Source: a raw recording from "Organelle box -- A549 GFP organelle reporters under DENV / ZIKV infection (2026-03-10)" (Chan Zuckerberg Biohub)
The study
Live A549 human lung adenocarcinoma cells, each well carrying one GFP-tagged organelle marker, were imaged in 3D every 6 hours on a spinning-disk confocal under four conditions: two uninfected control wells, one Dengue-virus well and one Zika-virus well.

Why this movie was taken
It is one field of many in a collection made to record organelle markers and label-free cell appearance with and without virus; it was not chosen for what it shows and may be uneventful. This field is from Zika-infected well D1. Left panel: GFP-tagged NPM1, a nucleolus marker, as a maximum projection that may not span the full cell depth (gamma 0.7; brightest parts can saturate). Right panel: label-free phase of the same field, one plane, reconstructed from brightfield. No channel reports which cells are infected. There are 4 frames, at 0, 6, 12 and 18 h after the first; filming began a few hours after virus was added, dose not given. Scale 0.353 µm per pixel. Cells can move, divide or detach unseen between frames. No correction for bleaching, drift or focus.

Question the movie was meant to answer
Do the NPM1 signal, the nuclei and the cells' shape or number change over 18 h in a Zika-virus well, and does any change differ from uninfected wells?

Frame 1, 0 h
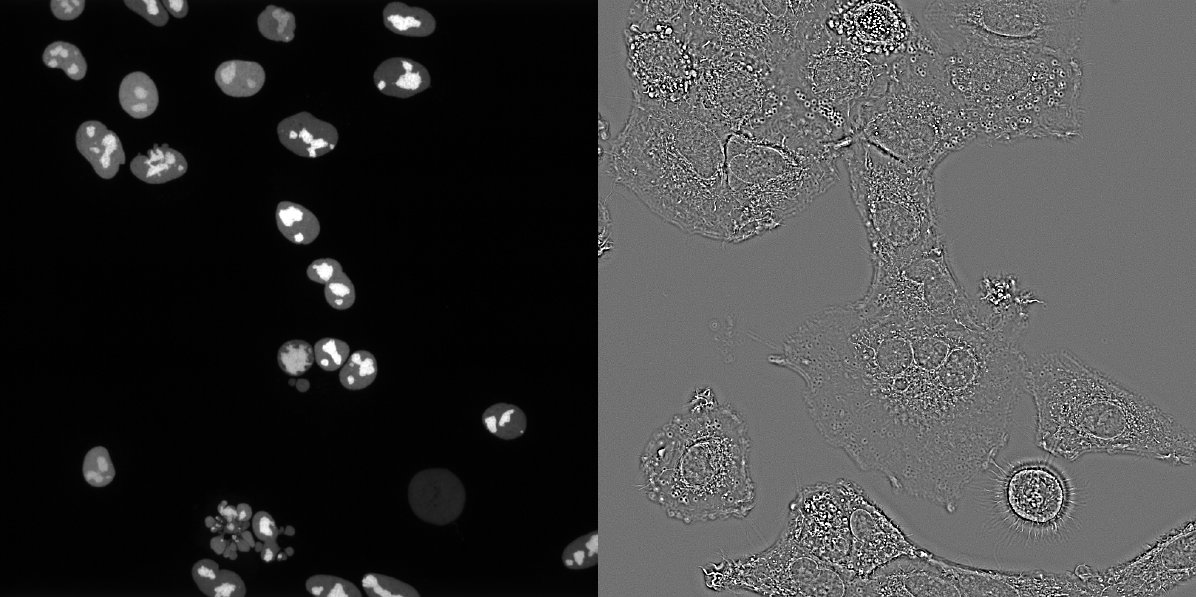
These A549 lung epithelial cells carry GFP-tagged NPM1, which concentrates in the granular component of the nucleolus, the liquid-like outer layer where ribosomal subunits are assembled. A smaller pool exchanges through the nucleoplasm, so the ratio between the two reports nucleolar state. Zika copies its RNA on ER membranes in the cytoplasm, but in other work flavivirus capsid protein also enters nucleoli. The experiment asks whether infection disturbs NPM1, nuclei or cell survival; nothing here shows which cells are infected.

Most cells are in interphase, spread and attached, with NPM1 held in one to several irregular nucleoli. A few nuclei have weaker nucleolar contrast and a relatively bright nucleoplasm, perhaps from differing expression or nucleolar activity. One rounded cell, anchored by radiating retraction fibres, has NPM1 spread dimly throughout, as expected in mitosis once the envelope opens and nucleoli disassemble.

Some nuclei are already abnormal. One broad, flat cell holds three nuclei, one mostly filled by a diffuse NPM1 mass, with small micronuclei beside it. Near the lower edge, NPM1 lies in a cluster of nuclear fragments, from either failed chromosome segregation or apoptosis. Such defects occur in uninfected cancer lines, so they form a baseline, not evidence of Zika.

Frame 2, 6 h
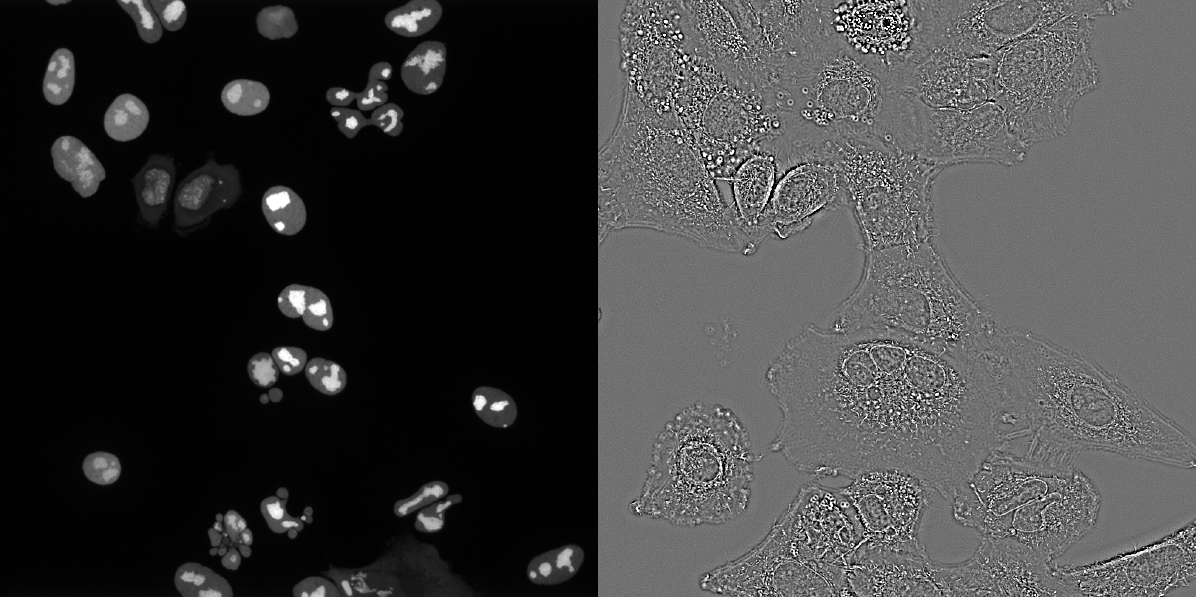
Division, rather than nucleolar collapse, explains most of the change. In the upper cluster, a cell whose single nucleus had a frayed edge at 0 h has probably given rise to the two small, still-rounded neighbours. NPM1 is spread through their cytoplasm and forms granular spots in their nuclei, as expected just after mitosis, when NPM1 is being re-imported and nucleoli are reassembling. A spread cell at the lower edge also has NPM1 in its cytoplasm.

Other mitoses probably ended badly. The rounded cell has re-spread with NPM1 back in nucleoli, but it now holds two elongated, distorted nuclei, seemingly in one cell, suggesting failed cytokinesis. Near the upper cluster, a large single nucleus has been replaced by two nuclei on either side of a new cell border. Each is pinched into lobes joined by a thin bridge, so this cell probably divided and its daughters rebuilt misshapen nuclei.

The lower fragmented nuclei lie in two spread, attached cells, so defective segregation fits better than the apoptosis suggested earlier. The trinucleate cell keeps its pattern. A compact, blebbed cell at the top edge has dimmer NPM1 and weaker nucleolar contrast, from stress or an approaching mitosis. None of this yet separates Zika from baseline instability.

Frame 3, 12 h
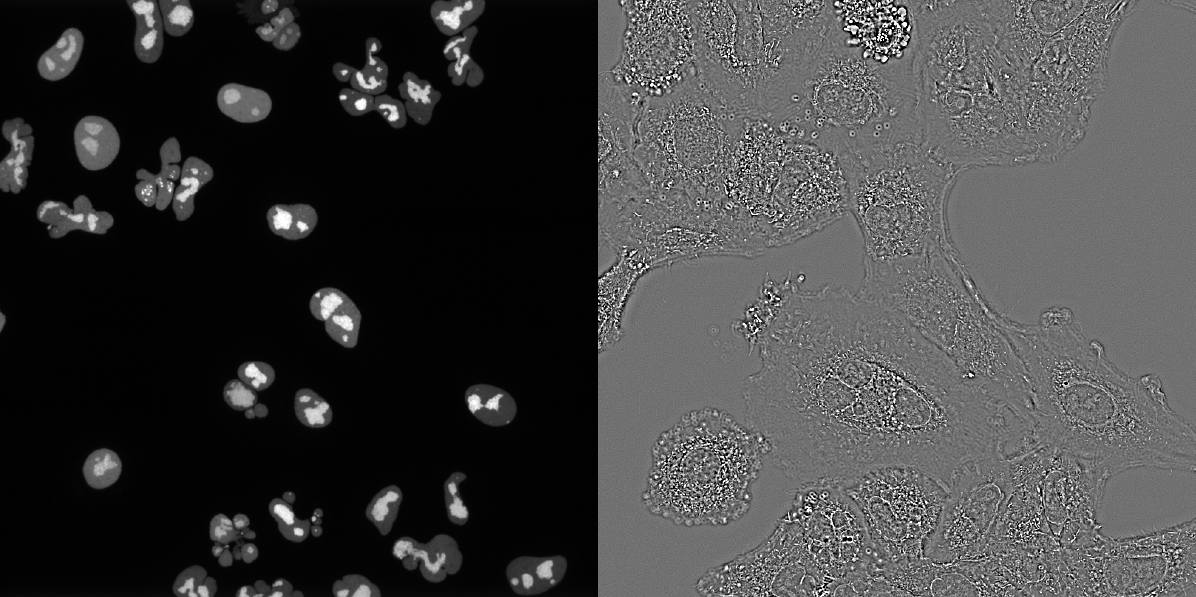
The cells have finished exiting mitosis, but several left it with misshapen nuclei. Where the two post-mitotic daughters lay, NPM1 has cleared from the cytoplasm, consistent with completed re-import. One probable daughter nucleus has rebuilt a ribbon-like nucleolus. Its neighbour is deeply lobed and holds only scattered NPM1 specks, with some lobes almost empty. Nucleoli form around rDNA, so uneven chromosome segregation could leave lobes without one; delayed reassembly is another possibility.

More lobed nuclei appear at the left and lower edges and at the upper right. At the left and upper right, a single oval nucleus with a ragged nucleolus at 6 h is gone and two lobed ones stand nearby, so division probably came first. About 10 of 21 whole nuclei are now clearly indented, against 2 of 16 at 0 h; in four uninfected fields at this hour about 6 of 66 are. The two distorted lower nuclei now lie well apart, apparently in neighbouring cells, which weakens my earlier reading of failed cytokinesis.

The compact, blebbed cell at the top has not simply lost its nucleoli: its nucleus is now several lobes, each with NPM1 foci as bright as at 0 h. Beside them a small round nucleus sits in a halo of cytoplasmic NPM1, so an abnormal mitotic exit fits better than apoptosis. The trinucleate cell and most round nuclei retain nucleolar NPM1, so there is no general nucleolar collapse.

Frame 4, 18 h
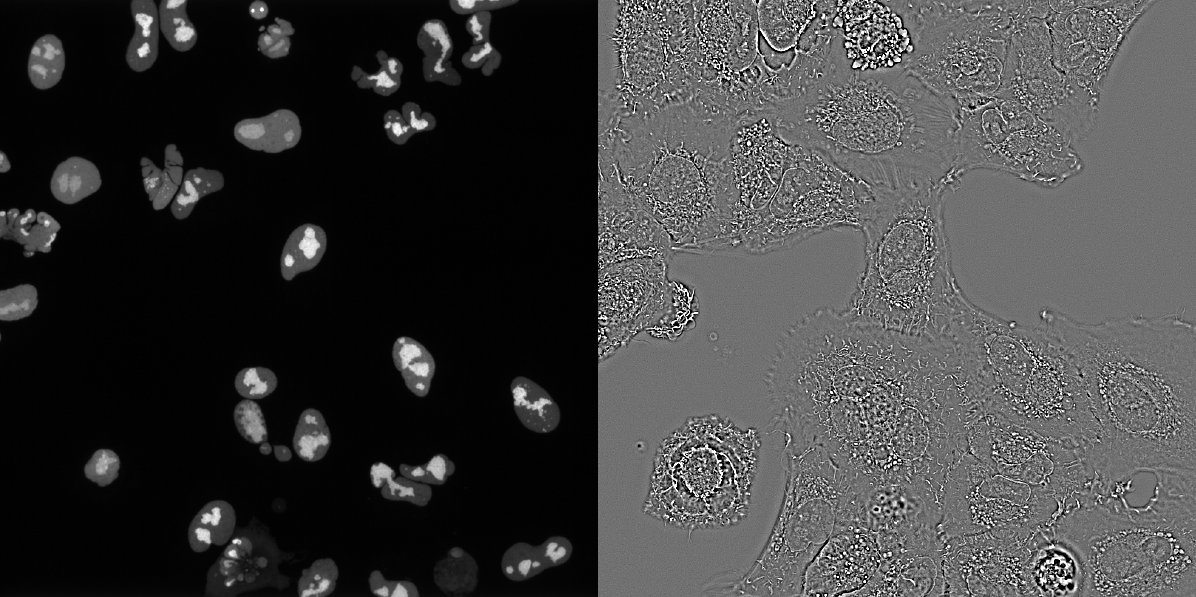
Most cells hold their nucleolar pattern, while a few look stressed or dying. At the lower edge, the rosette of small nuclei, probably the same fragmented cell as before, now sits in cytoplasm hazed with NPM1, suggesting nuclear envelope rupture or another abnormal mitosis. Its micronucleated neighbour is no longer recognisable; a globular body with faint NPM1 lies at its former place, so it may have died, though it could have moved or divided. A rounded cell nearby holds only dim, diffuse NPM1; its coarse internal globules favour death, but mitosis remains possible.

The isolated, vesicle-filled cell has its nucleus ringed by strong phase contrast, more marked than the partial rim seen earlier. That nucleus is about 108 µm², down from 139 at 12 h but close to its 117 at 0 h, and keeps a nucleolus. Zika causes cytoplasmic vacuolation in other cells [PMC7508361], but general stress could look similar.

The lobed post-mitotic nucleus still holds only faint NPM1 specks beside its ribbon-bearing neighbour, so simple delayed reassembly is now less likely than missing rDNA or blocked rRNA synthesis. In the trinucleate cell, the NPM1-filled nucleus, ragged from the start, has become mottled while the other two keep compact nucleoli, pointing to local nuclear causes.

The compact upper cell persists, its cytoplasmic NPM1 cleared and its nucleoli bright, which further supports mitotic exit over apoptosis. Nothing here shows field-wide nucleolar collapse. Lobed nuclei stay far commoner than in uninfected fields at this hour, about 9 of 21 against 5 of 74.

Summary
A549 cells keep NPM1 in nucleoli by binding it where ribosomes are built. They release it at mitosis and recapture it as daughter nuclei reform. At 0 h most nuclei held bright nucleoli, a rounded, probably mitotic cell had diffuse NPM1, and a trinucleate cell and a fragmented nuclear cluster were already present. By 6 h the rounded cell had probably re-spread with two distorted nuclei, two new daughters in the upper cluster still had cytoplasmic NPM1, and another division there had left two lobed, bridged nuclei. By 12 h the daughters' cytoplasmic pool had cleared, but one was lobed with only NPM1 specks, and lobed nuclei had become common elsewhere. A compact, blebbed cell at the top rebuilt nucleoli in a multilobed nucleus, so it probably left mitosis abnormally rather than dying. At 18 h lobed nuclei persisted. At the lower edge, a cell with a rosette of small nuclei had hazy cytoplasmic NPM1, its micronucleated neighbour was no longer recognisable, and a rounded cell was dying or dividing. Whether the distorted pair came from failed cytokinesis is unresolved. Most cells stayed attached with nucleolar NPM1.

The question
This movie, set beside controls, answers partly. NPM1 shows no field-wide loss from nucleoli: the median nucleolus-to-nucleoplasm contrast is about 4.4 at 0 h and 4.2 at 18 h, though the brightest nucleoli saturate. Nuclear shape changes most. Clearly indented or fragmented nuclei go from about 2 of 16 to 7 of 23, 10 of 21 and 9 of 21. In four fields from the two uninfected wells they stay near 2 of 53, 7 of 60, 6 of 66 and 5 of 74. A second field of the same Zika well rises from 1 of 16 to 5 of 20. So the rise differs from these controls in both Zika fields, but exact counts depend on how touching nuclei are separated, and one Zika well cannot separate virus from a well effect. This field also began with abnormal nuclei, and infected cells are unidentified. A few cells become compact or granular, but there is no obvious mass loss. Migration across the edges makes cell number unreliable.

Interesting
1. Lobed nuclei accumulate from 6 h. Here most seem to appear where one nucleus has been replaced by two, so division probably contributes; Zika increases mitotic errors in neural progenitors [PMC5180086]. In the second Zika field, however, two smooth nuclei appear to become scalloped without dividing, so interphase deformation is also likely. Zika gathers actin, tubulin and vimentin around the nucleus in Huh7 cells [PMC10766649], and perinuclear vimentin lobulates nuclei in a breast cancer line [PMC11647624]. Minute-scale imaging with chromatin and vimentin markers, with endpoint viral-antigen staining in replicate wells, would separate these routes.

2. Adjacent post-mitotic nuclei differ: one has a ribbon-like nucleolus, the other only specks through 18 h. Unequal rDNA inheritance or blocked rRNA synthesis could explain this. In the second Zika field, what is probably one pair of lobed nuclei has compact nucleoli at 6 h and specks at 12 and 18 h, which favours a later nucleolar disturbance. Zika and its capsid disrupt nucleoli in neural cells [PMC5709411]. The difference is clear, its cause a guess. rDNA FISH, a nascent-RNA pulse and capsid staining would test it. The trinucleate cell, whose nuclei also differ, offers a comparison within shared cytoplasm.

3. The isolated cell becomes granular by 12 h, and the partial phase rim around its nucleus becomes a strong ring by 18 h, while it keeps a nucleolus. Cytoplasmic remodelling may precede nucleolar damage, through infection or stress. Confidence is low from one cell. Staining for viral envelope protein, ER and cleaved caspase-3 would test it.

